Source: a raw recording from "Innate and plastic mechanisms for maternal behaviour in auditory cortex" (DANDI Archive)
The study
Mouse pups away from the nest emit ultrasonic distress calls, and virgin females can come to retrieve them while co-housed with a mother and litter. The authors imaged calcium in excitatory or inhibitory neurons of the auditory cortex of female mice while playing tones, pup calls and calls changed in tempo, to ask how much of the sensitivity to calls is innate and how experience and oxytocin shape it.

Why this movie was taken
It is one of many recordings made at successive stages of co-housing. This C57BL/6 virgin was imaged in vivo after 5 days of co-housing; her retrieval was tested every 12 hours. One prototypical call (j8a, with the commonest interval between syllables) and two non-prototypical calls (j1a, j3a) were played; sound times are not stored. Single grey two-photon panel: a calcium indicator (not named) in inhibitory neurons, brighter as calcium rises with firing. Imaged at about 3.9 frames per second; the clip lasts 58.11 s, cut from a longer recording (raw frames 707-940 of 1220). A 7-frame (1.8 s) running mean and spatial smoothing blur fast events; flickering grain is photon noise. Motion and bleaching are uncorrected, the scale is unknown, and the picture may be rotated or mirrored. The excerpt was not chosen for its content and may be uneventful.

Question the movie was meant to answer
Do inhibitory neurons in the auditory cortex of a co-housed virgin change their calcium signal while prototypical and non-prototypical calls are played, and which cells do so?

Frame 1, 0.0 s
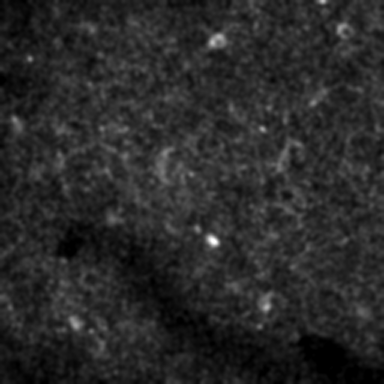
Inhibitory interneurons are a minority of auditory cortical cells, and they release GABA onto excitatory neurons and onto each other, shaping when and how strongly the local circuit answers a sound. When they fire, voltage-gated channels admit calcium, which binds the indicator and raises its fluorescence; clearance then takes far longer than a spike, so each cell reports recent firing rather than single impulses. In other work, cortical inhibition becomes better matched to excitation for pup calls as females gain maternal experience, with oxytocin aiding the change. Here the recording asks whether these cells in a virgin five days into co-housing respond to calls of common or altered tempo.

At this moment, few somata stand out, as expected for a sparse population. Two cells near the top edge show bright cytoplasm around a dark nucleus, the pattern of indicator excluded from the nucleus and a sign of healthy expression. Fainter somata and short processes lie in a dim neuropil of labelled dendrites and axons. The dark diagonal band and its patches are probably blood vessels or their shadows. The small, solid, brightest body could be an active cell, a process cut across, or an overfilled cell; a single frame cannot separate firing from indicator content.

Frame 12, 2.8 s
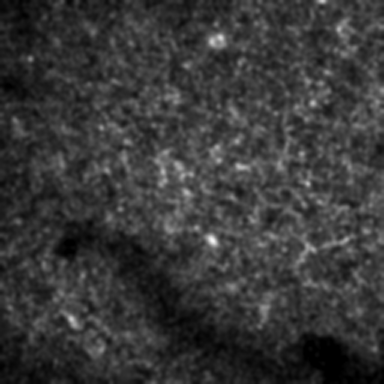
The inhibitory network's fine processes brighten together in the last second: the neuropil gains signal on both sides of the vessel, by roughly 40% above it, and a forked process, probably a dendrite, emerges from about 1.8 s and is clear by 2.8 s. Such shared brightening suggests that many interneurons received drive at once, letting calcium into dendrites and axons, as a sound or an arousal change might cause.

Most somata do not brighten in step. The ring-shaped cell near the top right keeps its own signal and loses contrast against the brighter neuropil. The soma and the compact body to the right of the vessel dim mostly between about 1.3 and 2.1 s, before the main gain, probably because the brain shifted slightly, perhaps as the mouse moved. A rounded cell at the lower left is the exception: it emerges as the neuropil rises, so it could be firing. Shift and activity may coincide, since movement also recruits cortical interneurons in other studies (PMC6751373). No individual cell can yet be called responsive, and the running mean blurs the true onset.

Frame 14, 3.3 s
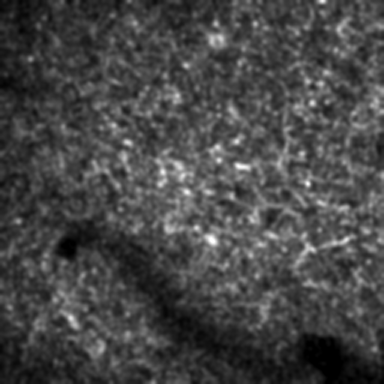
The fine processes of the inhibitory network keep gaining signal, which fits calcium entering dendrites and axons better than a change of focal plane. The gain is almost everywhere and hardly any structure loses light, as expected when many neurites are driven at once rather than exchanged. The forked dendrite, a long thin process above it and a short rod-like segment near the centre all strengthen along fixed paths through 3.1 s to 3.3 s. The unlabelled dark spot at the vessel's end looks more sharply bounded, as it should when the labelled tissue around it brightens.

The top-centre soma hardly changes, yet a short process above it, probably its dendrite, brightens strongly. Dendritic calcium can rise locally when drive does not make the cell fire much; in hippocampal interneurons, local dendritic transients occur in awake mice (PMC6428725). The rounded cell at the lower left keeps gaining above its surroundings, so it may be firing with the network. The running mean stretches the ramp, so the true onset is probably steeper. A small depth shift remains possible; a later fall in these same processes would support calcium.

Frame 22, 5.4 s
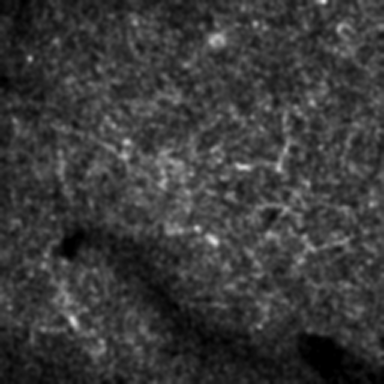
The shared signal in the interneurons' fine processes now subsides: the neuropil is strongest at about 3.6 to 4.1 s, at roughly twice its starting level, then falls across most of the field by 5.4 s. The forked dendrite dims while its branches stay traceable, and the bright rod near the centre weakens only modestly. The tissue holds its position during the fall, so calcium being pumped out after a shared bout of input or firing is the likelier cause. The event itself was probably only about 1.5 s long, since the running mean stretches its rise and fall.

The rounded cell at the lower left and the short process above the top-centre soma also decline, as calcium clearance in recruited cells would predict. The ring-shaped soma near the top right regains its outline and the top-centre soma becomes a clearer ring, mainly because the neuropil around them darkens; neither gains signal of its own. Thin processes left of centre also stand out more against the darker mesh, although a little refocusing could add to that. Neither soma's change can be called a response to a call.

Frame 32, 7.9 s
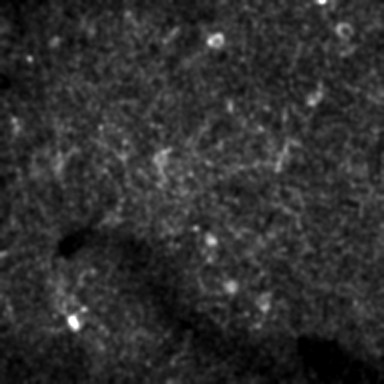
The sampled layer probably shifts now, after the shared neuropil signal has mostly passed. The neuropil holds a lower plateau until about 6.6 s and then falls, and the forked dendrite and central rod fade with it, as falling calcium in recruited neurites would produce. Their lost outlines do not themselves show refocusing, since a thin process sinks into the noise once it dims.

From about 6.4 s, however, several separate bodies emerge together: the compact body at the lower left, a rounded soma to the right of the vessel, the soma below the top-right cell and the crescent-shaped soma left of centre. The tissue slides slightly sideways over the same second, and the unlabelled vessel end changes shape, which calcium cannot explain. So this group gain probably includes movement in depth.

The compact body at the lower left brightens most: its signal roughly doubles between 6.4 and 7.2 s and is still high at 7.9 s. It could be firing, perhaps with movement, but its rise coincides with the shift. Further gain in one of these cells while its neighbours hold steady would be better evidence of activity.

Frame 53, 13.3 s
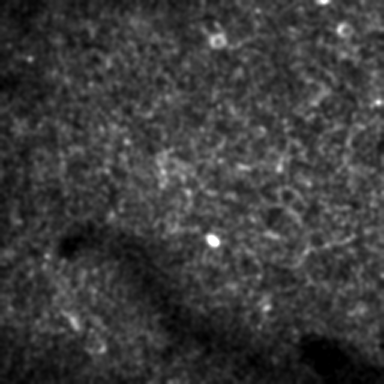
One interneuron profile now stands apart: the compact body just right of the vessel stays dim until about 10.5 s, more than doubles by 12.5 s, then stays bright. It rises about 1.5 s before the neuropil does, so a bout of firing that loads this cell alone with calcium is plausible. The whole tissue slides slightly sideways between about 11 and 13 s, however, so entry into focus is a serious alternative, and firing linked to the same movement is a third. The lower-left body falls mostly between 8.2 and 9.7 s, compatible with calcium clearance, but by 13.3 s it has become a thin streak, which suggests refocusing.

Between 12.5 and 13.3 s, the neuropil brightens widely. Fine processes on the right, including the forked dendrite of the first rise, strengthen around round dark gaps, probably unlabelled excitatory somata. The rounded cell at the lower left also returns as a faint ring, in the place where it appeared during the first rise, and the top-right soma begins to gain. The same neurites and the same cell brightening twice favours common drive. Without sound times, neither change can be assigned to a call.

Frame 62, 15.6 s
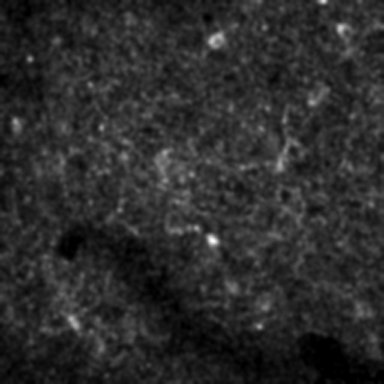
The second shared rise in the interneurons' fine processes peaks at about 13.8 to 14.3 s and subsides by 15.4 s, like the first. The forked dendrite of the first rise strengthens again along the same path, then fades with the mesh, as expected if the same neurites are recruited and then clear their calcium. A separate upright process above it, also branched, stays traced at 15.6 s. Common input to dendrites and axons, from sound or arousal, is therefore the likeliest cause.

Two somata follow the signal this time. The rounded cell at the lower left gains far more than its surroundings and falls again by 15.6 s, and the top-right soma gains about half as much again by 14.6 s before declining. Both could have fired with the network. The tissue also drifts back sideways during this interval, so slight refocusing may contribute, and the top-centre soma is mostly hidden by bright neuropil rather than changed.

The compact body beside the vessel dims from about 13.1 s, while neuropil is still rising. It could be clearing calcium after its own firing, or leaving focus as the tissue moves back; it does not follow the shared signal.

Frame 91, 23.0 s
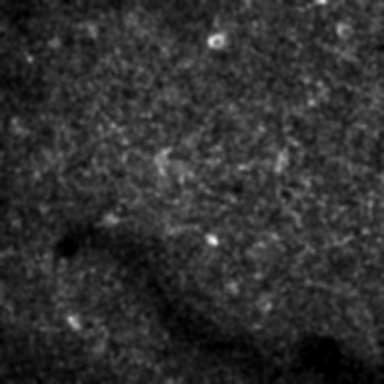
The interneurons' fine processes pass through a quiet stretch and then begin a third rise. Neuropil signal falls until about 18.2 s, stays low through 20.5 s, then climbs slowly across much of the field by 23.0 s, less steeply than in the first two rises so far. The top-centre soma remains a recognisable ring during the decline, so falling calcium in dendrites and axons is plausible there. The long arm of the forked dendrite, invisible in the quiet stretch, is faintly traced again by 23.0 s, a third return to the same path. The separate upright process fades almost completely by 18.2 s and returns as a thick stub with its branches poorly traced, so a small shift in depth may add to these changes.

The three rises begin roughly ten seconds apart. That spacing could reflect repeated sounds, but also recurring movement or arousal; three events without sound times cannot decide.

The compact body beside the vessel stays near its low level, with only a slight dip by 20.5 s and recovery at 21.8 s. The soma below the top-right cell breaks into specks, and a diffuse patch appears at the vessel's end, which suggests refocusing. No soma shows a convincing burst of firing.

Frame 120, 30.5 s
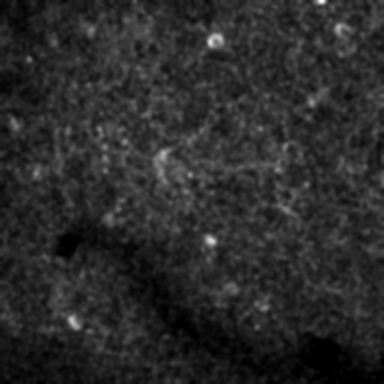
The third shared rise in the interneurons' fine processes peaks near 24.3 s and falls by 25.3 to 26.6 s, so the three peaks lie about ten seconds apart. It is the weakest so far, about 1.4 times the quiet level against roughly double before, so the network's recruitment varies between events. The regularity makes a periodic trigger such as sound playback more plausible, though a sound could also make the mouse move. The tissue hardly moves at the peak, and the long arm of the forked dendrite brightens along its earlier path, so calcium probably accounts for most of the rise.

The top-centre and top-right somata behave differently from the neurites: each dips or holds at the peak, then gains to a maximum at about 25.6 to 26 s before falling by 27.6 s. Firing that follows the shared input is possible, but the tissue drifts slightly as they gain, so better focus is not excluded.

From 28.4 to 30 s the lower-left body brightens by about half, again with a small sideways drift, as near 8 s. By 30.5 s a thin branched process nearer the centre, distinct from the forked dendrite, becomes clear while neuropil rises only slightly, so slow refocusing probably explains this selective return. The compact body beside the vessel shows no burst.

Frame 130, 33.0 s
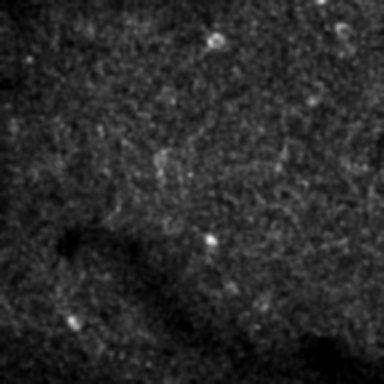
The sampled layer is shifting again, and the interneurons show no clear shared calcium rise by 33.0 s. On the right, the faint ring opens into a short upright process from about 32.3 s while the long horizontal process beside it fades. The branched process nearer the centre becomes harder to trace, and new thin, curved processes appear among the neuropil. The tissue slides slightly sideways over the same seconds, so one set of neurites replacing another fits a change of depth better than selective firing.

The compact body beside the vessel gains modestly from about 31.7 s and keeps that level, while the top-centre soma holds a similar ring. It also brightened near 12 s and recovered slightly near 21.8 s, each time shortly before a neuropil peak. It may therefore gain calcium repeatedly, perhaps with sound or arousal, but a recurring shift could carry it into focus on the same schedule. A neuropil rise over the next two seconds would support the ten-second rhythm.

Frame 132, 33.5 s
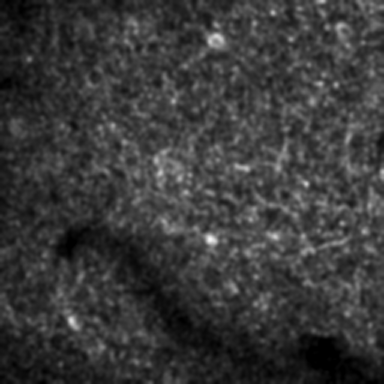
The interneurons' fine processes begin a fourth shared rise, meeting the prediction of the ten-second rhythm. Neuropil brightens modestly by 33.3 s and more strongly by 33.5 s, so a recurring trigger such as sound playback, or movement or arousal locked to it, is now more plausible. Thin curved processes on the right strengthen, and so does the oblique dendrite below them, which lies where the forked dendrite brightened in the earlier rises. A short rod matching the one in the first rise returns too. The same neurites brightening each time is what recruitment of the same cells by a repeated input would produce, with calcium loading their dendrites and axons.

A small shift may add to it, since a faint disc appears at the far left and the soma below the top-right cell fades into the mesh. The top-centre soma keeps its ring without clear gain, and the compact body beside the vessel holds nearly steady. The rounded cell at the lower left begins to gain slightly above its surroundings. Most somata therefore still give no sign of a shared burst of firing.

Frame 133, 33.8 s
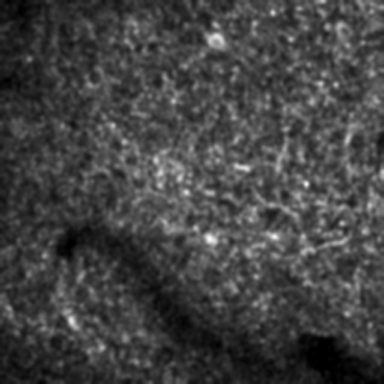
The fourth shared rise in the interneurons' fine processes continues: neuropil gains signal across much of the field, and the short central rod, the small bright spot to its right and the curved dendrite below all strengthen along unchanged paths. The tissue holds nearly the same position over this quarter second, so calcium entering these neurites under common drive is the likelier explanation.

Most somata again behave differently. The top-centre soma keeps most of its signal, with a softer ring, and the top-right ring loses contrast in the brighter mesh. The compact body beside the vessel gains little beyond the haze around it. The rounded cell at the lower left does gain above its surroundings, as in earlier rises. Round dark gaps, probably unlabelled excitatory cells, become more distinct around the curved dendrite, because they stay dark while labelled neurites brighten. Input that loads fine processes while most cell bodies stay quiet would fit synaptic drive too weak to make many of these somata fire strongly. The faint disc at the far left already fades, so it was probably a structure passing through focus rather than a cell becoming active.

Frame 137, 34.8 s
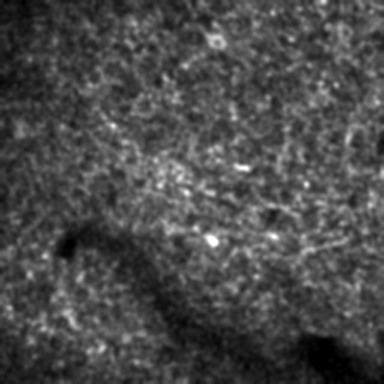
The compact body beside the vessel now separates from the rest of the inhibitory network. It is slightly dim and diffuse at 34.3 s, then brightens sharply by 34.6 and 34.8 s, while the neuropil roughly levels off and the rod and the small bright spot to its right hold nearly steady. A step this quick despite the 1.8 s averaging implies a larger raw change, so calcium loading by a short burst of firing is plausible, perhaps in response to sound or arousal. The body also becomes more solid and oval, however, as it would on entering focus.

Depth is probably still shifting: the upright process above the curved dendrite loses its outline, the lower-left body thins to a streak, and the top-centre soma shows a clearer nucleus but a dimmer rim.

This gain follows the start of the fourth rise, so my suggestion that the body brightens before each neuropil peak looks too simple.

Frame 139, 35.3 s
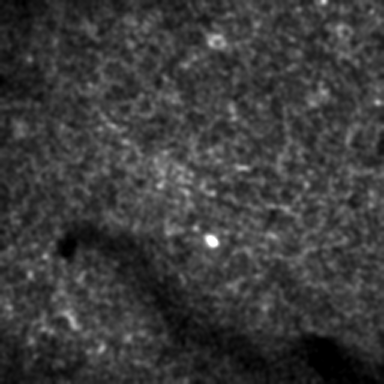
The fourth shared signal in the interneurons' fine processes is collapsing: by 35.3 s the neuropil darkens widely, and the central rod, the bright spot to its right and the oblique dendrite fade together. This fall comes roughly 1.5 to 1.8 s after the rise, about the width of the running mean, so the underlying event probably lasted little more than a second. Rapid clearance after brief shared input can explain this, because calcium is pumped out of thin neurites quickly. The oblique dendrite loses its outline mainly because it sinks toward the level of the mesh.

The top-right ring becomes clearer as the neuropil falls, chiefly by contrast, and a diffuse patch gathers below it, while the top-centre ring stays distinct. The rounded cell at the lower left loses its gain along with the neurites.

The compact body beside the vessel keeps brightening and becomes rounder and more solid. Its gain separates it from the shared fall and keeps a burst of firing plausible. The tissue is sliding slightly sideways as it gains, however, as it did when this body brightened near 12 s, so settling into focus remains possible; a gradual decline with its outline intact would favour calcium.

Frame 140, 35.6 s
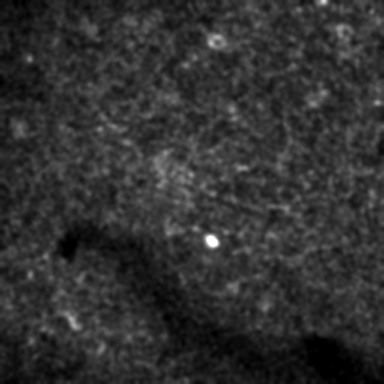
The fine processes of the inhibitory network keep losing signal: the neuropil darkens further by 35.6 s, and the rod, the oblique dendrite and the curved dendrite below it all dim. The top-right ring keeps its signal and the top-centre ring stays distinct, so the loss is confined mainly to neurites and to the rounded cell at the lower left. Most of the dimming processes still follow the same paths, as expected when calcium is cleared from dendrites and axons in place. The steepness probably reflects a short event leaving the running mean.

The compact body beside the vessel stays very bright and looks slightly fuller, against the shared fall. Sustained calcium after firing could explain this, as could better focus, since the tissue is still drifting slightly; its centre is saturated, so any further gain or early decay would be hidden.

The faint disc at the far left is visible again, so it is probably a dim soma near the focal plane rather than the passing structure I suggested.

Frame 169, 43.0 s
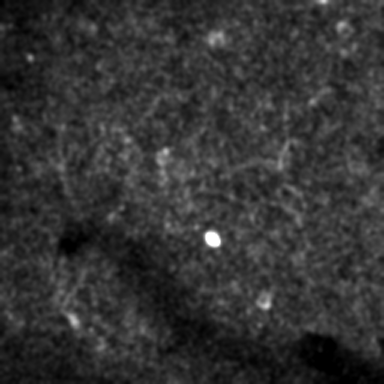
The compact body beside the vessel goes through a full cycle. It dims after about 36.1 s, is lowest at about 38 to 40.4 s, then brightens steeply through 41.7 s to its largest and most saturated by 43.0 s. Calcium clearance followed by renewed firing is plausible.

The tissue moves at the same time, however. From about 41 to 43.5 s everything slides sideways, by roughly a seventh of a soma's width by the end of it, the largest displacement so far. The top-centre ring blurs, a ring sharpens in the soma below the body, and a long process rejoins the upright one. The neuropil, low through 40.4 s, also climbs by 43.0 s, and this climb follows the movement rather than the steep course of the earlier rises. So the renewed gain in the body, and much of the early neuropil gain, probably reflect a new depth, or firing linked to the mouse moving, or both.

The body brightened near 12 s and near 35 s while the tissue was sliding too. Movement, as displacement or as a drive to this cell, may therefore explain its cycles better than the ten-second rhythm does.

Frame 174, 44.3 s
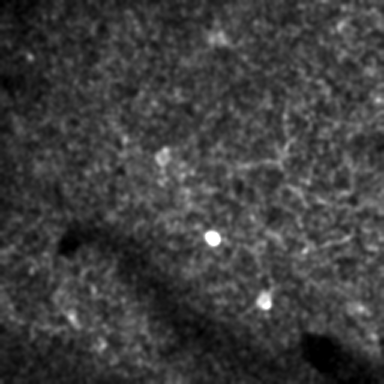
The inhibitory network enters its fifth shared rise, again about ten seconds after the last, which strengthens the case for a periodic trigger such as playback. Neuropil gains little until 43.8 s, then brightens quickly by 44.3 s, most on the right. The thin dendrite that appears there, with a bright spot at its near end, is in the same place as the oblique, forked dendrite of the earlier rises, so the same neurites are probably recruited again. The rounded cell at the lower left gains with them.

The ring-shaped cell below the compact body is the largest somatic gain so far: it brightens from about 42.8 s, ahead of the steep neuropil gain, and its dark nucleus partly fills in. Firing that loads it with calcium is plausible. It rises while the tissue is sliding to a new position, however, and short processes above it and to its lower left also become visible, as on entering better focus.

Depth is probably shifting too, since the top-centre ring has lost much of its signal, the top-right ring is blurred and a diffuse patch appears near the lower right. The compact body stays saturated, so it reveals little.

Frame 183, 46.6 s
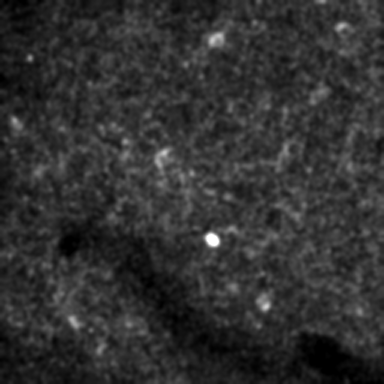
The fifth shared rise in the interneurons' fine processes ends within seconds, like the earlier ones. Neuropil stays high through about 45.6 s, then darkens steeply by 46.6 s, and the dendrite on the right and the bright spot at its near end fade out. The rounded cell at the lower left declines with them. The tissue has moved only part of the way back by then, while the neuropil has lost most of its gain, so calcium clearance in the neurites explains the fall better than the movement does. The returning top-centre ring and the faint disc at the far left do suggest that depth is changing as well.

The ring-shaped soma below the compact body dims from about 45.1 s, while neuropil is still near its peak, and loses most of its gain by 46.6 s, leaving a weak but recognisable profile in the same place. Having led the shared signal both up and down, it fits a short bout of firing followed by calcium clearance. But its rise and fall also follow the displacement closely, and its upward process disappears, so it may simply cross the focal plane.

The compact body stays saturated and only slightly smaller, so any decay in its centre remains hidden.

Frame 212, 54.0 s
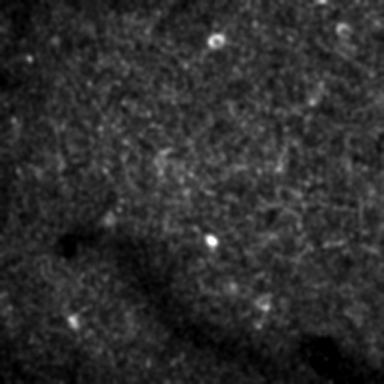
The inhibitory network passes through another quiet stretch and then begins a sixth shared rise on schedule. Neuropil signal falls by 47.9 s, stays low through 52.7 s and climbs by 54.0 s, about ten seconds after the fifth rise. Such regularity favours a timed trigger such as playback, though sound-locked movement would keep the same rhythm.

The top-centre soma shows its largest signal so far. It climbs from about 46.6 s to roughly double its usual level by 49.2 s, holds there until about 52.5 s and has lost a third by 54.0 s, before the neuropil has risen much. Sustained firing between the shared events would look like this. The soma below the top-right cell and the one to the right of the vessel gain over the same seconds, however, while the tissue drifts back and a thin oblique process appears around 49.2 s, so refocusing of a whole layer is also likely. A similar position near 40 s left this soma dim, so sideways position alone does not predict its gain.

The compact body beside the vessel shrinks by 50.2 s, compatible with calcium clearance, but shows no rebound before this rise, so its apparent lead is not consistent. The ring-shaped soma below it fades until about 51.5 s and partly recovers by 54.0 s.

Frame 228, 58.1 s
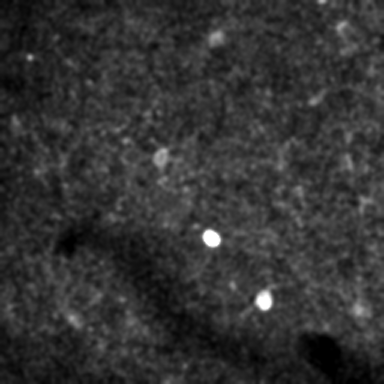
The ring-shaped soma below the compact body shows the strongest cellular gain of the clip. It brightens steadily from about 54.5 s, and by 58.1 s its dark nucleus is filled in and short processes extend from it. Neuropil peaks near 55.3 s and falls back by 56.8 s, though only to about a fifth above the quiet stretch, so this cell keeps rising after the shared event ends, unlike in the fifth rise, which it led. Sustained firing could load it this way.

The tissue slides again from about 54.5 to 56.3 s, by roughly an eighth of a soma's width, in the same direction as at the fifth rise, when this cell also brightened, and it stays displaced to the end. The compact body enlarges by 56.1 s and stays saturated, the crescent-shaped soma left of centre closes into a ring as it did near 44 s, and the top-centre soma loses most of its signal and blurs. One group of cells brightening as another fades in a displaced tissue points to a new depth, so refocusing is at least as likely as shared firing. Firing driven by the movement itself could add to it. Without sound times, no cell can be tied to a call type.

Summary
Auditory cortical interneurons release GABA onto excitatory cells and each other. Firing admits calcium, so indicator signal reports recent activity in somata, dendrites and axons. In this virgin, the fine processes brightened together six times, 10.2 s apart, peaking near 4, 14, 24, 34, 45 and 55 s, at roughly 1.4 to 2.1 times the quiet level. With the running mean undone, each main event probably lasted little more than a second. Almost every part of the labelled tissue gained, the same neurites returned, and at the first four peaks the tissue moved by only a few hundredths of a soma's width. Shared calcium entry therefore explains most of these rises, with movement in depth adding to the last two.

Individual somata mostly did not follow this signal. One rounded cell at the lower left did, gaining above its surroundings at every peak. The compact body beside the vessel (rises by 12.5, 36, 43 and 56 s) and the ring-shaped soma below it (near 45 s and again at 58 s) changed more, but their largest gains came as the tissue slid sideways. The top-centre soma was brightest from 49 to 52.5 s, between shared events.

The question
The movie answers this in part. Inhibitory neurons do change their signal, and the shared neuropil rises probably follow sound playback. Another recording of this field, at the same stage and with prototypical calls only, shows brightenings on the same 10.2 s cycle at the same point of the frame count, with some cycles missed; a recording from another mouse hearing tones brightens about every 5.1 s. No sound time is stored, so this remains an inference, and a sound may act partly through movement: brief sounds can trigger whisking within about 0.1 s (PMC13326863). The best candidate for a cell on this cycle is the rounded cell at the lower left (faint ring at 2.8 and 13.3 s, lost between rises); the top-right soma joined only at 14 s. The compact body (bright at 35.6 and 58.1 s) and the ring-shaped soma (weak at 35.6 s, very bright at 58.1 s) may be firing, driven by movement, or entering focus. Prototypical and non-prototypical calls cannot be compared.

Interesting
1. The neuropil rises keep a 10.2 s rhythm but vary in size, the third and sixth being weakest. The variation could reflect call type, arousal or adaptation. I am confident of the rhythm, fairly confident that playback sets it, and unsure of the cause of the variation. Aligning raw, motion-corrected frames to sound times, with pupil and movement records and a calcium-insensitive second label, would separate these.

2. Fine processes brighten strongly while most somata do not. A short process above the top-centre soma, probably its dendrite, gains at each peak while the soma hardly does. Synaptic drive that rarely makes these cells fire would do this, as would axons of interneurons lying outside the plane. Confidence is moderate. Imaging dendrite and soma of one cell in two planes would test it.

3. The compact body and the ring-shaped soma brighten together when the tissue slides, near 43 and 56 s. They could be interneurons driven by movement, perhaps of one subtype, or cells lifted into focus. Confidence is low. Volumetric imaging with a running record, followed by subtype staining, would tell.

4. Inhibitory processes outline round dark gaps at 13.3 s, probably unlabelled excitatory somata. They could be perisomatic axons, as basket cells form in other cortex, or just passing neurites. Confidence is low. Labelling excitatory cells and staining for parvalbumin and presynaptic markers would tell.

